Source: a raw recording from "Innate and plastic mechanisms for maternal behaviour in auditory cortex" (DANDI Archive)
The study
Pups away from the nest emit ultrasonic distress calls, and virgin females can learn to retrieve them while co-housed with a mother and litter. The authors imaged excitatory or inhibitory neurons in female auditory cortex during tones, pup calls and calls morphed in tempo, to ask how much sensitivity to calls is innate and how experience and oxytocin shape it.

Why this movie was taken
Mouse NV108 (C57BL/6) is a pup-naive virgin, never co-housed, serving as a control for hearing calls under the microscope on three consecutive days; this is day 1. Tempo-morphed calls (changed interval between syllables) were played; the file label names call 71b, listed as a prototype. Its other numbers are unexplained and sound times are not stored. One grey panel shows a calcium indicator (type not recorded) in excitatory neurons, brighter as calcium rises with firing. Raw frames 761-994 of 1620, about 0.256 s apart; the clip runs 0-58.11 s. A 7-frame (1.8 s) running mean and 1.3 px smoothing blur brief events; fine flicker is photon noise. Contrast is fixed; motion and bleaching are uncorrected. Scale unknown; orientation may be rotated or mirrored. The excerpt was not chosen for content and may be uneventful.

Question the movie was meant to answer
Do excitatory neurons in a naive female's auditory cortex change in brightness while tempo-morphed pup calls are played, and if so which cells and when?

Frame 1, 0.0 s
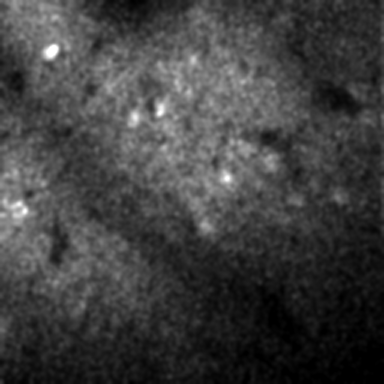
This is the auditory cortex of a virgin female who has never lived with pups, seen through a calcium indicator in her excitatory neurons. Sound-driven input from the thalamus and from other cortical cells depolarises these neurons; when they spike, voltage-gated channels admit calcium, which the indicator binds and reports as a rise over fractions of a second and a slower decay. Local inhibition normally keeps such firing sparse, and in naive females it is thought to limit which call tempos can drive a cell. The experiment asks which cells respond to calls with altered spacing between syllables before any maternal experience.

At this moment only a handful of compact cell bodies stand out from a diffuse haze, which is probably neuropil, the mesh of labelled dendrites and axons. A pair and a single cell lie within the central patch, and a very bright body sits apart near a corner. Near one edge, a ring-like profile suggests indicator in the cytoplasm around a dim nucleus. Dark gaps are probably blood vessels, and the broad dim regions may reflect shading by vessels or weaker expression. One frame cannot separate firing from high resting calcium, heavy expression or an unhealthy, indicator-filled cell; only changes over time can.

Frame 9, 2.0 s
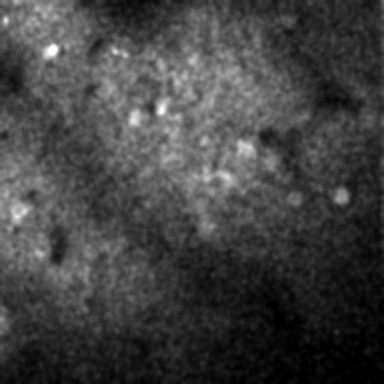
Several excitatory neurons are changing their calcium independently, some taking it up while others clear an earlier load. The clearest rise is in an isolated round cell body on the side of the field away from the ring-like cell: its signal above the haze roughly doubles in two seconds, while its dimmer neighbour barely changes. A second cell, against a dark vessel-like gap, also brightens. A brief burst of spikes could do this, with the running mean stretching the rise.

The ring-like cell peaks near 0.8 s and has lost about a third of its contrast by 2.0 s. The very bright corner body is clipped by the display at first and then begins to shrink. Both probably fired shortly before or as the clip began, so the corner body is less likely to be permanently indicator-filled. The single cell in the central patch also loses its compact peak, leaving a faint arc. Two small spots near the patch edge emerge together and are strongest at about 1.5 s, probably stretches of process that filled with calcium. The dark gaps vary no more than the photon grain, so movement is not needed to explain these changes.

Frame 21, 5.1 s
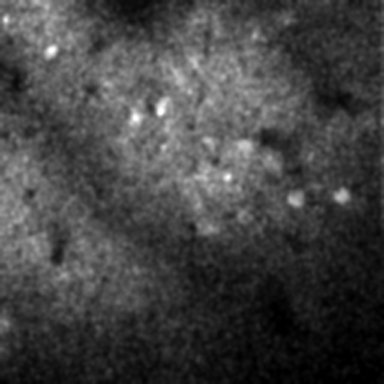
One neuron below the patch fires, and a process in the patch probably carries a calcium rise too. The round cell below the patch climbs out of the haze from about 2.0 s, peaks near 3.8 s and has lost almost half of that signal by 5.1 s. It rises and fades in place beside gaps that stay put, as a spike burst followed by clearance would look. In the central patch the arc gives way to a thin branching streak, brightest near 3.1 s and gone by about 4.6 s, leaving a compact spot at one end. This is probably a dendrite that filled with calcium and cleared.

The dim neighbour of the isolated round cell stays faint until about 3.1 s and then roughly doubles its contrast by 5.1 s, while its partner rises only modestly. The ring-like cell keeps losing signal over the whole interval and the corner body declines as well, both probably still clearing calcium. The haze itself brightens by several per cent near 3 s, which may report wider activity in the neuropil. Without sound times, none of this can be tied to a call.

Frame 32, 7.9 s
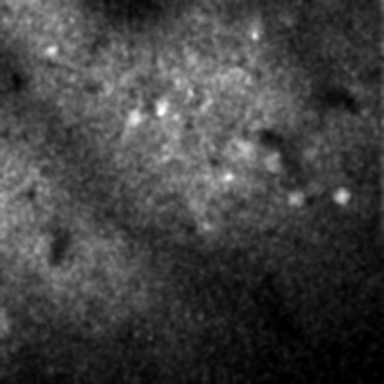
A small structure at the far edge of the patch shows a calcium transient. The tiny spot there strengthens from about 5.1 s, is brightest near 6.7 s and has clearly dimmed by 7.9 s, when a faint tail is visible. The compact shape and tail suggest a dendrite, or the cap of a cell body with its process, that filled with calcium during a spike burst and is now clearing it. The surrounding tissue does not shift with it.

The inner isolated cell, which had brightened to approach its partner, peaks near 6 s and then declines a little, as a smaller transient would. Its outer partner keeps rising slowly, so the two neighbours are not locked together. The ring-like cell is now lost in the haze, and the corner body fades steadily, as expected if both are completing the clearance of an earlier load. The neuron below the patch is also falling. Sharper or softer outlines of the vessel-like gaps and the vessel-adjacent cell are within the photon grain and do not indicate a change of depth.

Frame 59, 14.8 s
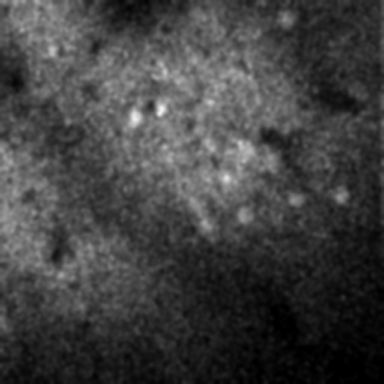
The strongest sign of firing so far comes from a round cell body beyond the patch edge. It is barely visible at 9.2 s, emerges by 10.2 s, peaks near 11.5 s and fades to a dim disc by 14.8 s. A fast rise and slower decline fits a spike burst loading the cell with calcium that is then cleared. The nearby tiny spot fades over the same seconds, but it is a separate structure whose own transient was already declining.

Two other neurons rise at nearly the same time. The outer isolated cell reaches a peak near 10.2 s and has lost more than half of that signal by 14.8 s. The ring-like cell returns from the haze to a modest peak at about 10.5 s and fades by 14 s. Their peaks fall within about 1.3 s of the far cell's, so shared input is possible, although three cells could also coincide by chance.

The soft, round cell below the patch emerges again from about 13.3 s at exactly its earlier place and is bright at 14.8 s, so one neuron is probably firing in repeated bouts.

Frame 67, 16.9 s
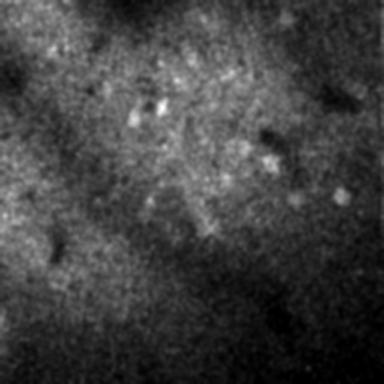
The excitatory neurons change one by one, and the cell beside the vessel-like gap gives the clearest new rise. It climbs from a faint body at 14.8 s to a bright, compact one by about 16.4 s, nearly doubling its signal above the haze. The gap beside it keeps its outline to within the photon grain, so a spike burst raising its calcium is a better explanation than the cell body moving into focus.

The outer isolated cell reaches its low point around 16 s and then turns sharply upward by 16.6 s, while its inner partner hardly changes. Two neighbours a short distance apart are therefore being driven separately.

The soft cell below the patch loses more than half of its signal by 16.4 s without moving, consistent with clearance of calcium after its burst. A small body with a faint process at the patch margin starts to brighten from about 16.4 s; its rise is only beginning. The firing looks staggered here, with no sign of a group response in this interval.

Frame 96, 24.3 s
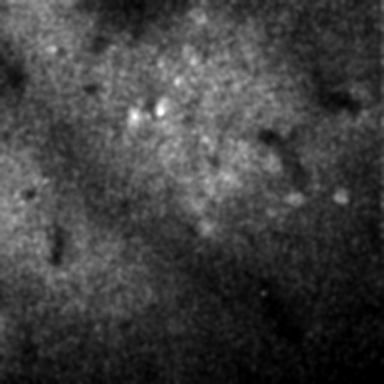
One excitatory neuron, at the far margin of the patch, now gives the clearest sign of firing so far. It is barely visible at 19.5 s, clips the display from about 20.5 to 21.5 s, then drops by 23.0 s to a dim disc. A spike burst that admits calcium, followed by clearance, explains this steep rise and slower fall. Neighbouring gaps and the central pair stay as they were.

Other cells fire around it at different moments. The small body at the opposite patch margin completes a short transient, peaking near 17.9 s and gone by 19.5 s. A cell at the field edge beyond the isolated pair rises to a peak near 18.7 s and decays over about four seconds. The outer isolated cell strengthens until about 19.7 s and then loses roughly half its signal, so it has now gone through more than one separate rise. The vessel-adjacent cell falls back from its earlier peak, with only a small second rise near 19.5 s. Firing is sparse and staggered, and without sound times even the strong burst could be spontaneous or call-evoked.

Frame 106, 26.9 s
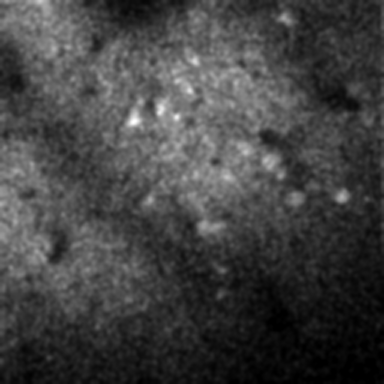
Several neurons and small processes begin to brighten together, the first sign of shared activity in the clip. From about 25 s two faint bodies emerge well beyond the near edge of the patch, and by 26.1 to 26.9 s two small spots beside the central pair, the body at the patch margin, the lone cell near the far corner, the outer isolated cell and the elongated cell below the patch are all rising. The haze starts to brighten at the same time, probably because labelled dendrites and axons in the neuropil are becoming active too.

A wave of shared input, whether from the thalamus, from other cortical cells or from a change in arousal, could start such a near-simultaneous rise. Tissue moving in depth is less likely, since the vessel-like gaps and the central pair change no more than the photon grain allows. The vessel-adjacent cell brightens modestly as well, showing a round body with a slightly darker middle, as expected of cytoplasmic indicator around a dimmer nucleus. The bodies have not yet peaked, so their decay cannot be judged.

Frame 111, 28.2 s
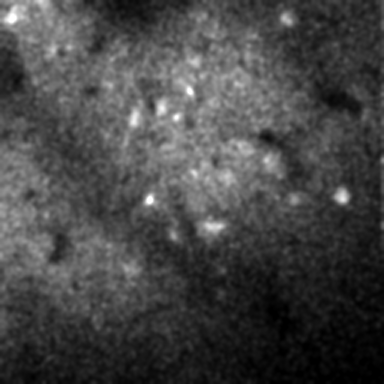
Many neurons are firing together. The small body at the patch margin, on the opposite side from the vessel-adjacent cell, rises from a smudge at 26.9 s to an intense, compact spot by about 27.6 s. Within the same second or so the elongated cell below the patch doubles its signal, a smaller cell beside it emerges, two small spots near the central pair sharpen, and the outer isolated cell and the lone cell near the far corner strengthen. A body right in the corner of the field, farther out than the very bright one seen at the start, also lights up.

The haze across the field is now about 8 to 12% brighter than at 24 s, which fits a wider rise in neuropil activity, although so even a change cannot be assigned to neuropil alone. So many rises within about a second and a half are more than independent firing would be expected to give. A call or a spontaneous network event could be the trigger. The two faint bodies beyond the patch already dim, but the gaps and central pair show no change beyond grain, so movement is an unlikely cause.

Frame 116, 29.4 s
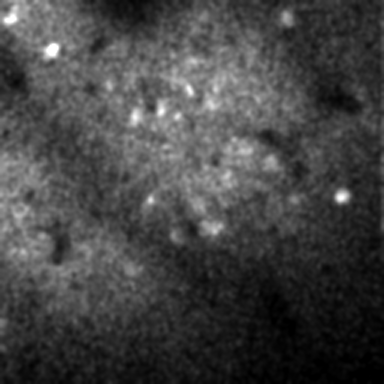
The bright corner neuron joins the group just after the others. At the place of the very bright body seen at the start, it is barely above the haze at 28.2 s, stands out by 28.4 s, and from about 28.9 s is among the brightest bodies in the field. A burst of spikes admitting calcium explains so large and abrupt a rise. Since this cell was bright, faded and is now bright again, it is an active neuron and not one permanently filled with indicator. The plateau is partly display clipping and is still shorter than the averaging window, so it does not show sustained firing.

Cells that led the shared rise are now past their peak. The small body at the patch margin loses signal in place, leaving a broader dim profile, and the elongated cell below the patch and the smaller cell beside it decline as well. Decay of this kind is what calcium clearance after a common burst should produce. The outer isolated cell is still climbing and its partner does not join, so the response recruits some neurons and leaves others out.

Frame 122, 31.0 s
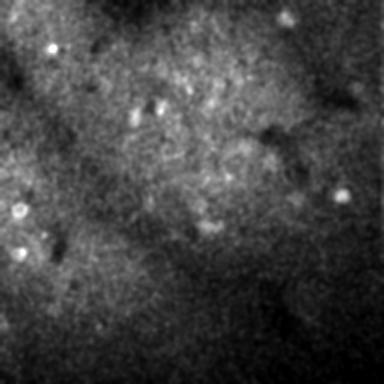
Two neighbouring excitatory neurons near the field edge fire together, about two seconds after the wider group. The ring-like cell seen at the start strengthens from about 29.7 s and by 31.0 s has a crisp bright rim around a dim centre, as expected when calcium rises in indicator-filled cytoplasm around a nucleus with little indicator. The cell beside it starts at about 29.2 s and climbs to a compact bright body that peaks close to 31.0 s. The vessel-like gap between them and the patch is unchanged beyond grain, so local co-activation, perhaps through a shared input, is the better explanation.

The members of the earlier group are clearing calcium. The body in the extreme corner has lost half its signal by 30.5 s, the patch-margin body fades, and the corner neuron that fired last shrinks from its clipped peak but stays bright. The outer isolated cell peaks near 29.7 s and begins to decline. The central pair keeps a steady signal throughout, so even this busy period does not engage every labelled cell.

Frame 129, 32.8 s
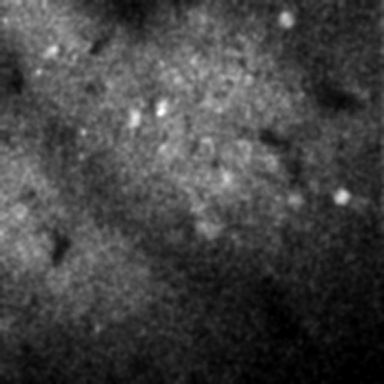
The two edge neurons that fired together now clear their calcium together but at different rates. The compact neighbour has lost half its signal by about 31.7 s and most of it by 32.8 s, while the ring-like cell falls more slowly and still holds nearly half of its peak. A common change of focus has no support from the gap beside them, whereas separate decay from separate calcium loads fits well, so the earlier co-activation stands. The loss of the crisp rim probably reflects falling contrast against photon grain.

The corner neuron drops steadily and by 32.8 s is a faint, irregular body, consistent with clearance after its burst. The cell below the patch and the patch-margin body also return toward the haze.

The lone cell near the far corner goes the other way, brightening modestly to about 32.5 s, so it has probably fired again. The outer isolated cell stays bright but declines slowly. After the busy period around 27 to 31 s, activity is becoming sparse again.

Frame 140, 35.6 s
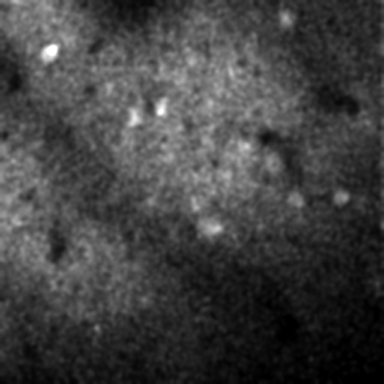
The excitatory neuron near the corner fires again. It is nearly lost in the haze by 33.8 s, returns as a small spot from 34.3 s, then jumps between 35.1 and 35.6 s to a compact body brighter than any other in the field. A spike burst admitting calcium best explains so large a step within half a second. It sits at exactly the place that lit up near 28.4 s, so this neuron fires in separate bouts, and its fading after 30 s was calcium clearance.

The elongated cell below the patch climbs from about 34.8 s and has nearly doubled its signal by 35.6 s, close enough to the corner neuron's step that the two could share an input. At the field edge, a cell beyond the isolated pair is only just starting to emerge.

The outer isolated cell loses about half of its signal over the interval, as slow clearance would produce, and the ring-like cell sinks back into the haze. The gaps and the central pair stay steady within the grain. Without sound times, neither burst can be tied to a call.

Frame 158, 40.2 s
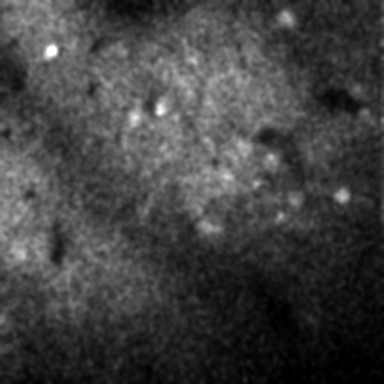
The corner neuron carries a large calcium load and then slowly clears it. Its clipped core grows until about 36.9 s and then contracts steadily to roughly a quarter of that area by 40.2 s, still very bright. The plateau in display value is clipping, so the true decline probably began earlier than it looks.

A cell at the field edge, beside the vessel-like gap beyond the isolated pair, fires briefly: barely above the haze at 35.6 s, brightest at 37.1 s and mostly faded by 39.9 s. The lone cell near the far corner rises again to about 37.5 s and then declines. Both return to the same outlines they had before, as transients in fixed cell bodies should.

From 37.9 s, tiny spots and a short streak appear together at the patch margin, are brightest near 39.2 s and weaken by 40.2 s. Their shared time course suggests branches of one neuron, or of neurons firing together. The cell below the patch declines gradually, and at the opposite field edge the neighbour of the ring-like cell starts to brighten at about 39.7 s. Call responses remain unresolved.

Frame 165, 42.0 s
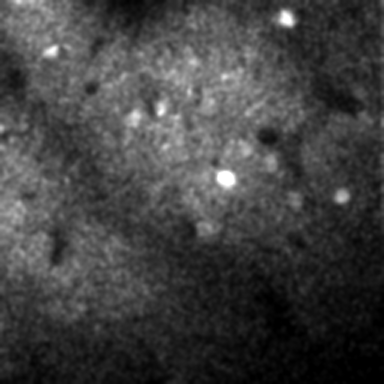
An excitatory neuron near the lower margin of the central patch now gives one of the strongest firing signals in the clip. It is a faint spot until about 41.0 s, becomes intensely bright by 41.5 s and broadens into a full soma-sized body that saturates the display. A strong spike burst, probably several action potentials in quick succession, would admit enough calcium to do this. The small dark gap beside it and the central pair do not change. Its decay has not begun, and the running mean blurs the true onset.

It does not act alone. The lone cell near the far corner climbs from about 40 s to its highest level so far by 42.0 s. At the opposite field edge the ring-like cell and its neighbour again rise together, both peaking near 41 s, and two or three small spots in the patch brighten between 40 and 42 s. Shared input is therefore likely for at least some of these cells, and the pairing at the field edge has now repeated.

The corner neuron continues to decline, and the tiny marginal spots clear. Whether a call triggered the burst remains unknown.

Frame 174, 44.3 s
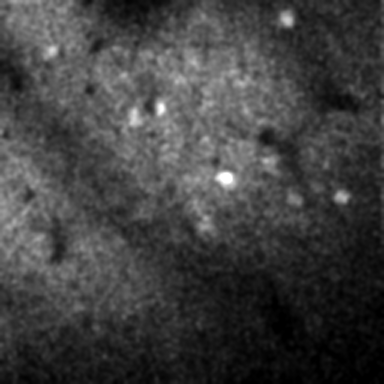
The strongly firing neuron now appears to be clearing its calcium. Its saturated core is widest between about 42.5 and 43.0 s and has contracted to about half that area by 44.0 s, leaving a dimmer margin around it. The small dark gap beside it persists, which favours real decay after the burst, with pumps and exchangers probably removing calcium. Because the display saturates, the decline may have begun earlier.

The lone cell near the far corner falls by about a third over the same seconds. Its rise and fall roughly accompany the burst, so shared input remains possible. The corner neuron goes on fading from its much earlier burst, and the ring-like cell and its neighbour sink back into the haze within about two seconds.

Several tiny spots in the patch stand out near 43 s and are mostly gone by 44.0 s. They brighten within a few tenths of a second of each other, probably as dendrites or axons filled with calcium. The isolated pair and the central pair change little, and no new cell body fires.

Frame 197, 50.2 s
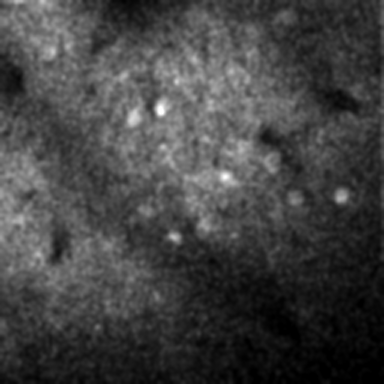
The strongly firing neuron continues to clear its calcium, supporting a real burst at about 41-42 s. Its saturated core shrinks until about 46.3 s, and by 48-50 s the signal levels off as a small spot still above its level before the burst. Continued sparse spiking or slow clearance of a large load could hold it there. The central pair stays steady throughout.

The lone cell near the far corner loses about half of its signal between 44.3 and 46.3 s and decays on to a faint outline. Its soma is still present in the same place, so falling calcium explains the loss.

A cell below the patch fires: barely visible at 47.1 s, it emerges by 48.1 s and has almost tripled its signal by 50.2 s, a slow climb that suggests spiking continued over seconds. A small spot beyond the patch brightens briefly near 48.6 s. The outer isolated cell sinks until about 48 s and then turns up sharply, rising again by 50.2 s. These events are staggered, and nothing in this interval looks like a shared response.

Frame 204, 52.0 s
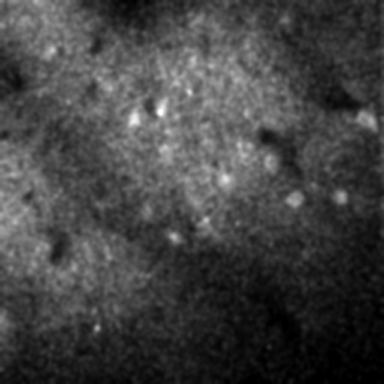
Two excitatory neurons fire within about a second of each other. A cell at the field edge, tucked against the vessel-like gap beyond the isolated pair, is absent until about 50.7 s, barely visible at 51.2 s and a clear wedge-shaped body by 51.7 to 52.0 s. It stands where a cell brightened briefly near 37 s, so one neuron has probably fired again. The gap it adjoins is unchanged beyond grain, which favours calcium entry over a soma moving into focus.

The inner isolated cell steps up from about 50.7 s to a level half as high again by 52.0 s, while its outer partner passes its peak near 50.7 s and declines. Opposite changes in two neighbours show that they are driven separately.

The cell below the patch peaks near 51 s and begins to fade. The haze brightens by several per cent around 51 s, which may mark a broader, weaker rise in the neuropil. The compact spot in the patch, the remnant of the earlier burst, dims a little further. A call could have prompted these rises, but nothing here shows it.

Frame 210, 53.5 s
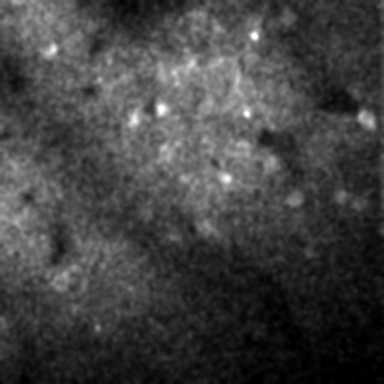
Two small structures fire almost together, probably parts of active neurons in or just outside the patch. A compact spot in the patch strengthens from about 51.7 s and is intense at 53.0 to 53.5 s, with a fine vertical streak running toward it. A second spot beyond the patch margin, where one had flashed near 6 to 7 s, rises from a smudge at 52.2 s to intense by 53.5 s. The streak is probably a dendrite lit up by the same calcium rise as the spot beside it. The two spots could belong to one branching cell or to two cells with shared drive; a single plane cannot tell.

Both isolated cells dim over the interval, the outer one most, and the cell below the patch loses more than half of its remaining signal, as clearance after their earlier rises would produce. The edge cell holds near its peak and shows no decay yet. The vessel-like gaps and central pair stay within the grain, so a movement to another depth is not needed to explain this interval. The remnant of the earlier burst stays bright beside its dark gap.

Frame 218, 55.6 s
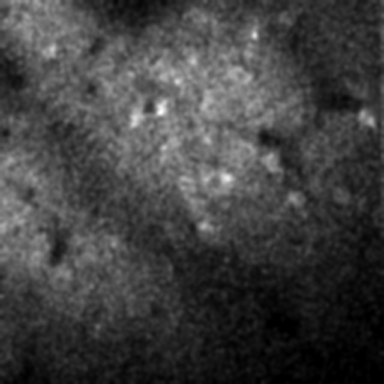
The recent transients now decay in place, with no new burst of firing. The compact spot in the patch drops back to the haze by about 55 s, and the streak leading to it fades with it, which supports the view that both belonged to one process or small cell that filled with calcium and cleared it. The spot beyond the patch margin lasts longer: it peaks near 53.8 s, is still strong at 54.8 s, and then loses about half its signal by 55.6 s. Its slower fall suggests a larger load or more spikes.

The edge cell dims modestly, as the start of calcium clearance would look. The outer isolated cell declines to the faintest level of the clip so far, while its inner partner holds.

The remnant of the earlier burst stays bright. A faint ring beside it may be a second soma with a dim nucleus, but it is close to the photon grain and cannot be interpreted safely. The gap between the central pair and the pair itself show no lasting change.

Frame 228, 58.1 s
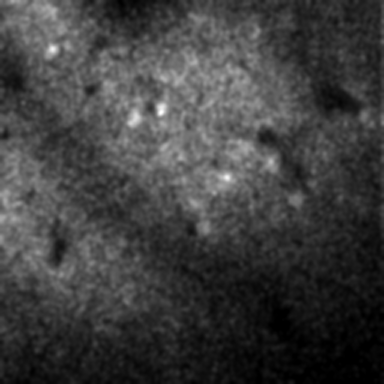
The last transients finish clearing, and no strong new burst begins. The edge cell falls steadily to a smudge by 57.3 to 58.1 s, about five seconds after it fired, a decay in keeping with calcium being pumped out. The gap against it keeps its outline within the grain, so loss of focus is not needed. The spot beyond the patch margin likewise fades into the haze.

The outer isolated cell sinks to well below its level at the start, while its inner partner remains visible, so the two neighbours end as they began, out of step. The remnant of the earlier burst persists as a small bright spot, and both cells of the central pair stay bright and steady, perhaps because their resting fluorescence is high.

The corner neuron looks compact and slightly brighter from about 57.3 s, but the change is small and uncertain beside its earlier bouts. The clip closes on quiet, staggered decay. Without sound times, whether calls drove any of the earlier firing is unresolved.

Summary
Spiking in excitatory auditory cortex neurons admits calcium, which the indicator reports as a rise and slower decay. About twenty cell bodies and small processes brighten and fade in place over a haze that is probably neuropil. Vessel-like gaps and the central pair change no more than photon grain, so drift in depth is not needed to explain these events, although a small axial movement cannot be excluded. In a second recording of this field many of the same sites light up at other times, as resident neurons would.

Most firing is staggered: a cell near the far corner at 10-15 s, one at the far patch margin at 20-23 s, a patch neuron at 41-46 s. The exception is about 26-31 s. Some nine sites brightened within about 1.5 s while the haze rose by 8-12%; the corner neuron joined at 28.4 s and two edge neurons near 30-31 s. Several cells rose together again near 40-42 s.

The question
Partly. Excitatory neurons clearly change brightness, and which and when can be listed, but the movie cannot show that calls cause it. The best single cells are the patch neuron (saturated 41.5-45 s), the corner neuron (bright at 0 s, about 28-32 s and 35-41 s) and the far-margin neuron (20-23 s). The lone far-corner cell, the ring-like cell and its neighbour, the edge cell, the outer isolated cell and the cells below the patch also fire in bouts. Without sound times, each rise could be evoked or spontaneous, and tempo selectivity cannot be judged. One naive female cannot show an effect of experience. Small responses may be missed: single spikes are mostly undetected in this kind of population imaging even with a good indicator (PMC8060029), and each sound strongly drives under 5% of cells in awake rat auditory cortex (PMC2214813).

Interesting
1. The shared rise at 26-29 s exceeded what independent firing would be expected to give. A call, arousal or a spontaneous network event could cause it. I am fairly confident it is real neuronal activity and have no confidence about its cause. The even rise of the haze could include a change in overall brightness. Sound onsets, silent trials and pupil or movement tracking would decide.

2. The ring-like cell and its neighbour rose together twice, near 31 and 41 s. The ring-like and outer isolated cells both peaked near 10, 20, 30 and 41 s, the ring-like cell only weakly near 20 s and the outer one weakly near 41 s. A sound repeated about every ten seconds would give this, but so could chance in a short clip; my confidence is low. The stimulus log or the whole recording would test it.

3. The patch neuron's signal declined over several seconds and levelled off above its earlier level. Continued spiking, a large calcium load or slow indicator kinetics could explain this. I am confident of the decay, but saturation hides its true peak. Unclipped traces, a known indicator and simultaneous cell-attached recording would separate the causes.

